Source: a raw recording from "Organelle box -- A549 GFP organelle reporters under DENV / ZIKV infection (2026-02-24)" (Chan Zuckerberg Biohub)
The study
Live human lung adenocarcinoma cells (A549), each well carrying one GFP-tagged organelle marker, were imaged in 3D by spinning-disk confocal every 6 h in two uninfected wells, one dengue-infected well and one Zika-infected well.

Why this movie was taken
It is one field of uninfected control well B3, one of 17 control fields with this marker, for comparison with 9 dengue and 9 Zika fields. It was not chosen for what it shows and may be uneventful. Left: GFP-tagged VPS35, a marker for retromer/endosomes, as a maximum projection that may not span the whole cell depth. Right: label-free phase, one plane. Both are grey; 0.352 µm per pixel, each panel about 210 µm wide. Four frames, at 0, 6, 12 and 18 h after the first; in infected wells filming began a few hours after virus was added. No virus was added here. Fluorescence is reduced in size and shown at gamma 0.7 with fixed contrast; the brightest parts can saturate. Bleaching, drift and focus are uncorrected. Cells can move, divide or detach unseen between frames, and fields of one well may overlap.

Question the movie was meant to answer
Without infection, how do the VPS35 signal and the cells' number, shape and arrangement look over 18 h, and does anything change?

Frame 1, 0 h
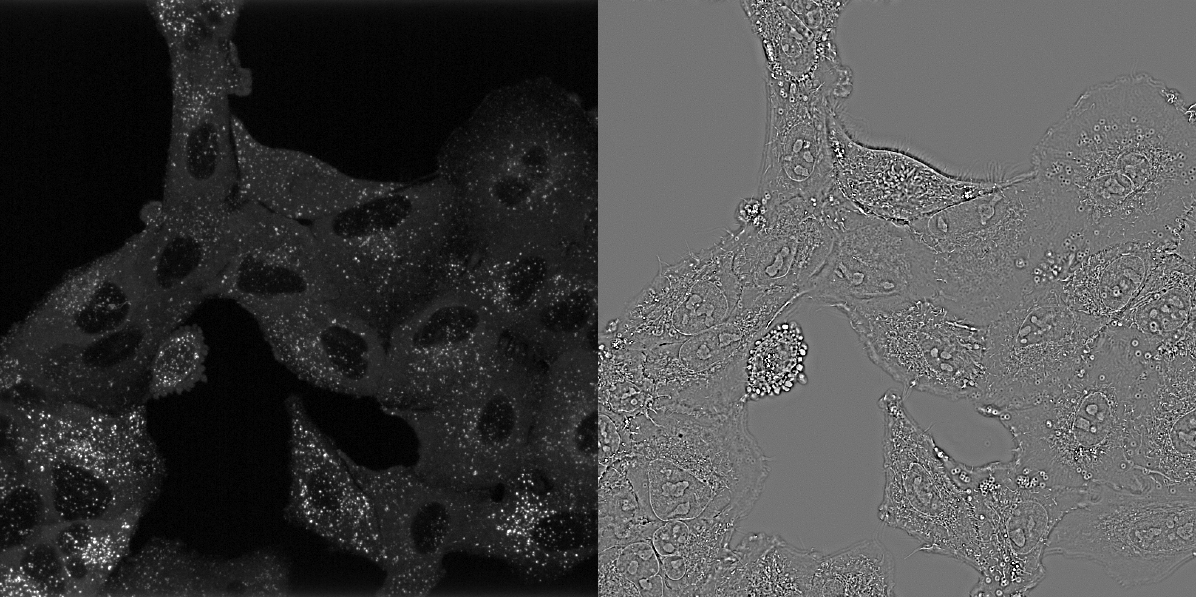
These A549 cells, a lung adenocarcinoma epithelial line, are using retromer to rescue cargo from endosomes. From other work, VPS35 is the scaffold of the VPS26-VPS29-VPS35 trimer, which cycles between cytosol and endosomal membrane. There, with Rab7 and sorting nexins, it sends receptors and transporters back to the Golgi or the plasma membrane instead of to lysosomes. Dengue and Zika enter through endosomes and remodel membranes, so this uninfected well shows how much retromer and cell arrangement vary without virus.

Both VPS35 pools are visible now: discrete puncta, presumably retromer-coated endosomes, over a dimmer cytosolic haze that is largely excluded from the nuclei. The few puncta over nuclei probably lie above or below them, flattened in by the projection. Puncta spread through the cytoplasm and in some cells gather beside the nucleus. Neighbours differ strongly, with the brightest, densest puncta in a few cells such as those at the lower left, so variation between cells exists without infection.

The cells form a joined but incomplete sheet, mostly flat and well spread, with nucleoli visible in phase, and they border open gaps. One small cell at a gap edge is rounded and covered in blebs yet keeps VPS35 puncta; it may be dying, detaching or respreading, which one frame cannot settle.

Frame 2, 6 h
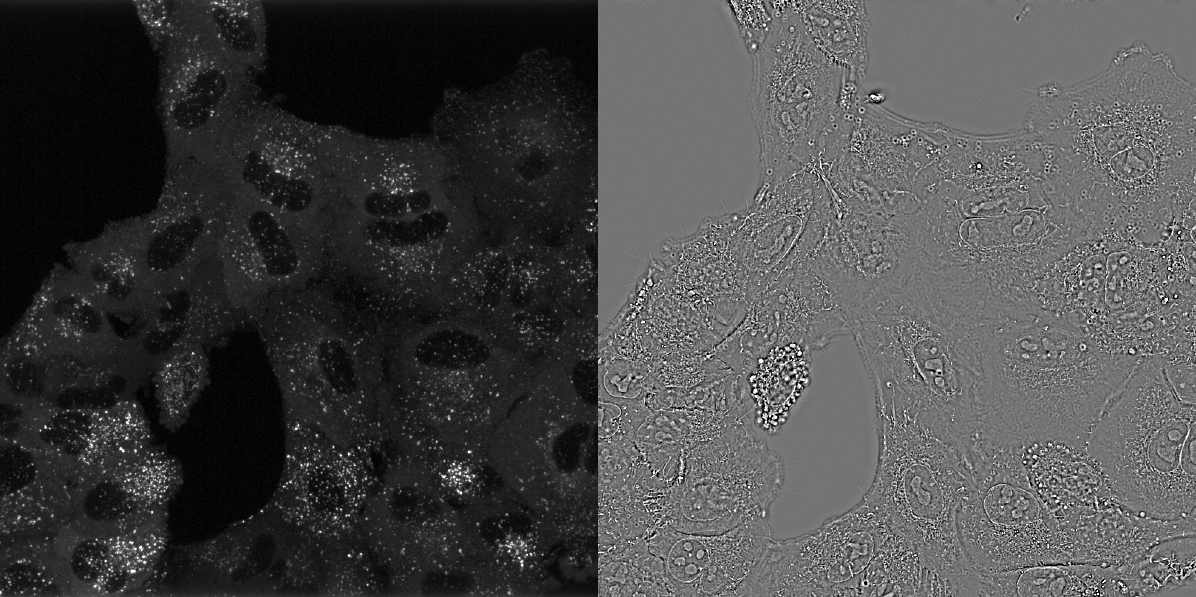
The sheet is closing its gaps as uninfected cells spread and move. The side arm of the central opening has filled, the cell that pointed into it has broadened and joined its neighbours, and the open area has fallen by about half, from roughly 4,900 to 2,300 µm². The right-hand margin of the remaining gap is now a smooth arc, as is the upper free edge, while the left margin stays uneven. In other epithelia, such inward-curving edges favour purse-string movement and outward-curving ones favour crawling (PMC12527913). Actin is not labelled here, so tension is only probable.

More nuclei are visible, some in close pairs. Two lie flattened against each other where one large nucleus lay at 0 h, each with VPS35 puncta gathered on its outer side, as daughters of one division might arrange them. Recent division is therefore likely, but pairing alone does not show it: a very large cell beside the upper free edge already had two abutting nuclei at 0 h and still does, so it is probably binucleate.

VPS35 remains split between puncta and cytosol, with puncta slightly more gathered beside nuclei. Dynein may be drawing endosomes toward the Golgi region, but this is a guess. Neighbours still differ strongly.

The blebbed cell, apparently the same one, has elongated and keeps its puncta. Its six-hour persistence makes rapid apoptotic breakup less likely, but its fate is unresolved.

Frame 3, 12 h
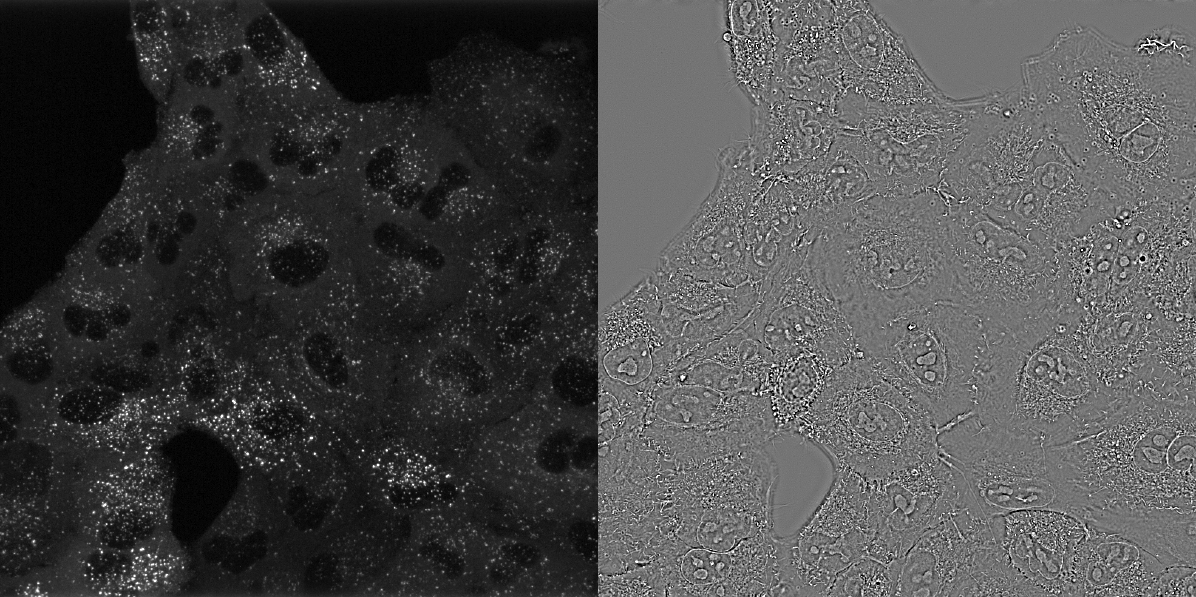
The uninfected sheet keeps closing and filling in. The central gap has lost about two-thirds of its 6 h area, from roughly 2,300 to 700 µm², mostly at its upper end and along its right side. A cell rich in VPS35 puncta, probably the one that flanked the gap at 6 h, now borders it. Spreading and crawling from the margins, perhaps with some actomyosin tension, would explain this. The outer left margin has also advanced.

More nuclei occupy the field, especially in the upper strand, so division, immigration or both are adding cells. The two nuclei once pressed together appear to have separated, each keeping its own VPS35 cluster, which favours recent division, though six-hour gaps make identities uncertain. Other pairs have not parted: the very large cell near the upper edge still holds two abutting nuclei, and a second abutting pair first seen at 6 h persists. Several nuclei look lobed, so nuclear profiles are not an exact count of cells.

The blebbed cell is probably still present as a compact, granular cell about 15–20 µm across near its old position, now hemmed in by neighbours. It shows fewer large blebs and a clearer nucleus, but beads still line its outline. It may have partly respread, or a neighbour may overlap it; its fate stays open.

VPS35 remains punctate plus cytosolic. Some cells keep juxtanuclear clusters, others have scattered puncta, so the earlier gathering is not a field-wide trend.

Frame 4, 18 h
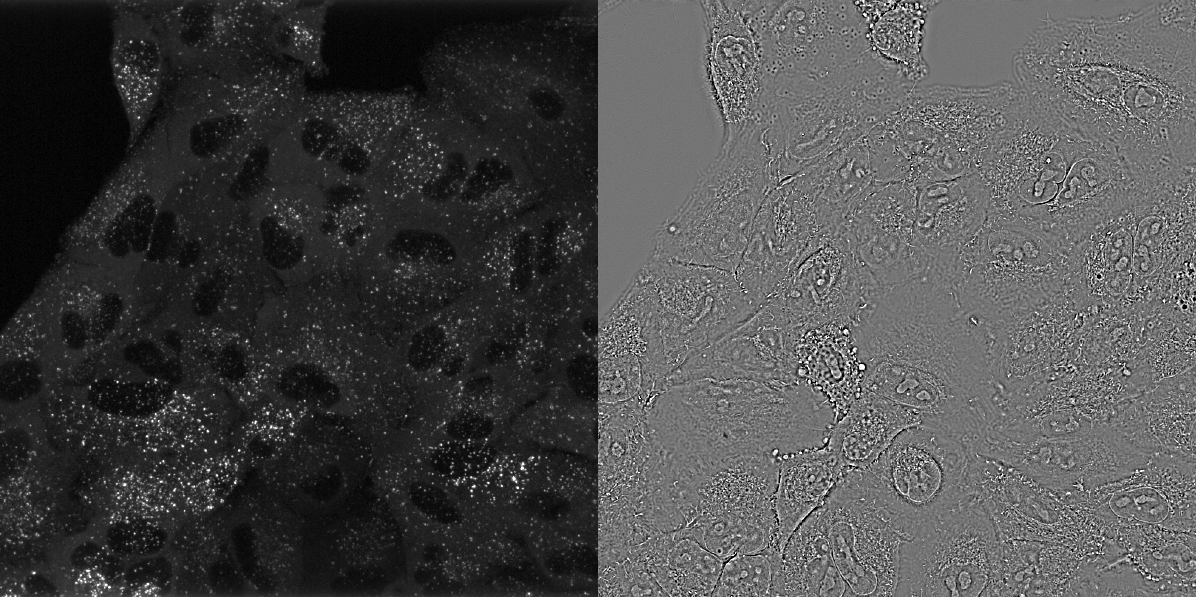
The sheet has sealed its internal gap, and several cells share the site. A broad cell on the left, with a stretched nucleus at its rear, puncta in its middle and a smooth lamella, reaches the upper part of the former hole. Below it, puncta belonging to a second cell and a small, wedge-shaped, puncta-rich cell occupy much of the rest. This fits spreading and crawling by several neighbours, and purse-string tension cannot be excluded. Phase shows a beaded contact along the broad cell's front, continuous with beads around the blebbed cell, so the beads may be blebs or retraction remnants as well as a remodelling junction.

The wedge-shaped cell and a second compact, puncta-rich cell lie where one large puncta-rich cell bordered the gap at 12 h. They could be its daughters, but no mitosis was seen, and contraction or replacement would look similar.

The outer left margin has advanced and straightened, while the upper strand has rearranged: a spindle-shaped, puncta-rich cell lies along its edge and a compact, granular cell beside the notch. The very large cell near the upper edge still has its two abutting nuclei, so it is probably stably binucleate.

A granular, blebbed cell, probably the same one as before, is conspicuous again close to the sealed site. Its persistence argues against rapid death; chronic stress, slow death or sitting atop the sheet are all possible.

VPS35 remains punctate plus cytosolic, with strong differences between neighbours and no field-wide shift.

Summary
In these uninfected A549 cells, retromer works on endosomes while the epithelial sheet fills its open spaces. From other work, VPS35 moves between cytosol and endosomal membrane, where retromer saves cargo from lysosomes. Both pools are visible throughout, as puncta over a haze dimmest in nuclei.

At 0 h, spread cells form an incomplete sheet around a branched gap of roughly 4,900 µm². It falls to about 2,300 µm² at 6 h as the side arm fills, and to 700 µm² at 12 h; by 18 h several cells share its site. Spreading and crawling probably did most of this, with tension possible at the smooth, inward-curving margins. Division, immigration or both added cells: roughly 25–30 nuclei are visible at 0 h against 40–50 at 18 h, though lobed and paired nuclei make counts approximate. No mitosis was caught.

Juxtanuclear VPS35 clusters were slightly commoner at 6 h, but no lasting trend followed. A blebbed cell was clear at 0 and 6 h; probably the same cell is compact and granular at 12 h and conspicuous again at 18 h, its fate unresolved.

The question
The movie answers it largely for this field. Without infection, VPS35 stays punctate plus cytosolic in all four frames, with strong differences between neighbours. Puncta per covered area, mean signal and its punctate share change by only about one-tenth. Cell arrangement does change: the sheet grows from about 55% to 80% of the field, nuclei become more numerous, cells reshape, and the internal gap closes. Much of the rise in nuclei goes with newly covered space, so crowding within the sheet changes less. Most cells remain flat and joined, without widespread rounding or loss.

Three other control fields, two from another well, also fill in and keep a similar punctate signal. Small changes in VPS35 amount still cannot be judged, because bleaching and focus are uncorrected and the brightest puncta may saturate. Six-hour gaps cannot separate division from immigration.

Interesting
1. Some cells, notably at lower left from 0 h, carry much brighter, denser puncta than neighbours, with less obvious difference in haze. They may have more endosomes or recruit more retromer, though tag expression could differ. The difference is clear, its cause uncertain. Measure puncta-to-cytosol ratios and total VPS35, with Rab7 staining.

2. At 18 h, puncta-rich cells meet at the closed gap: a broad one with its nucleus at the rear and two small ones where a single large puncta-rich cell lay at 12 h. The small pair may be daughters, and endosomes may simply occupy available cytoplasm. A role for retromer in spreading is a low-confidence guess, since other work assigns β1-integrin exit from endosomes to Retriever (PMC13399975). Test closure after VPS35 knockdown and rescue, with Retriever loss for comparison.

3. Paired nuclei have more than one meaning here. One pair appears at 6 h and seems to part by 12 h, as after division; another stays abutting from 6 to 18 h; and one large cell holds two nuclei in all four frames, so it is probably binucleate. Lobed nuclei at 12 and 18 h also occur in other control fields, so they need no virus; abnormal mitosis, imaging stress or overlap could explain them. A round, granular outline at 18 h does not establish mitosis. Use a chromatin label, membrane marker, shorter intervals and unimaged controls.

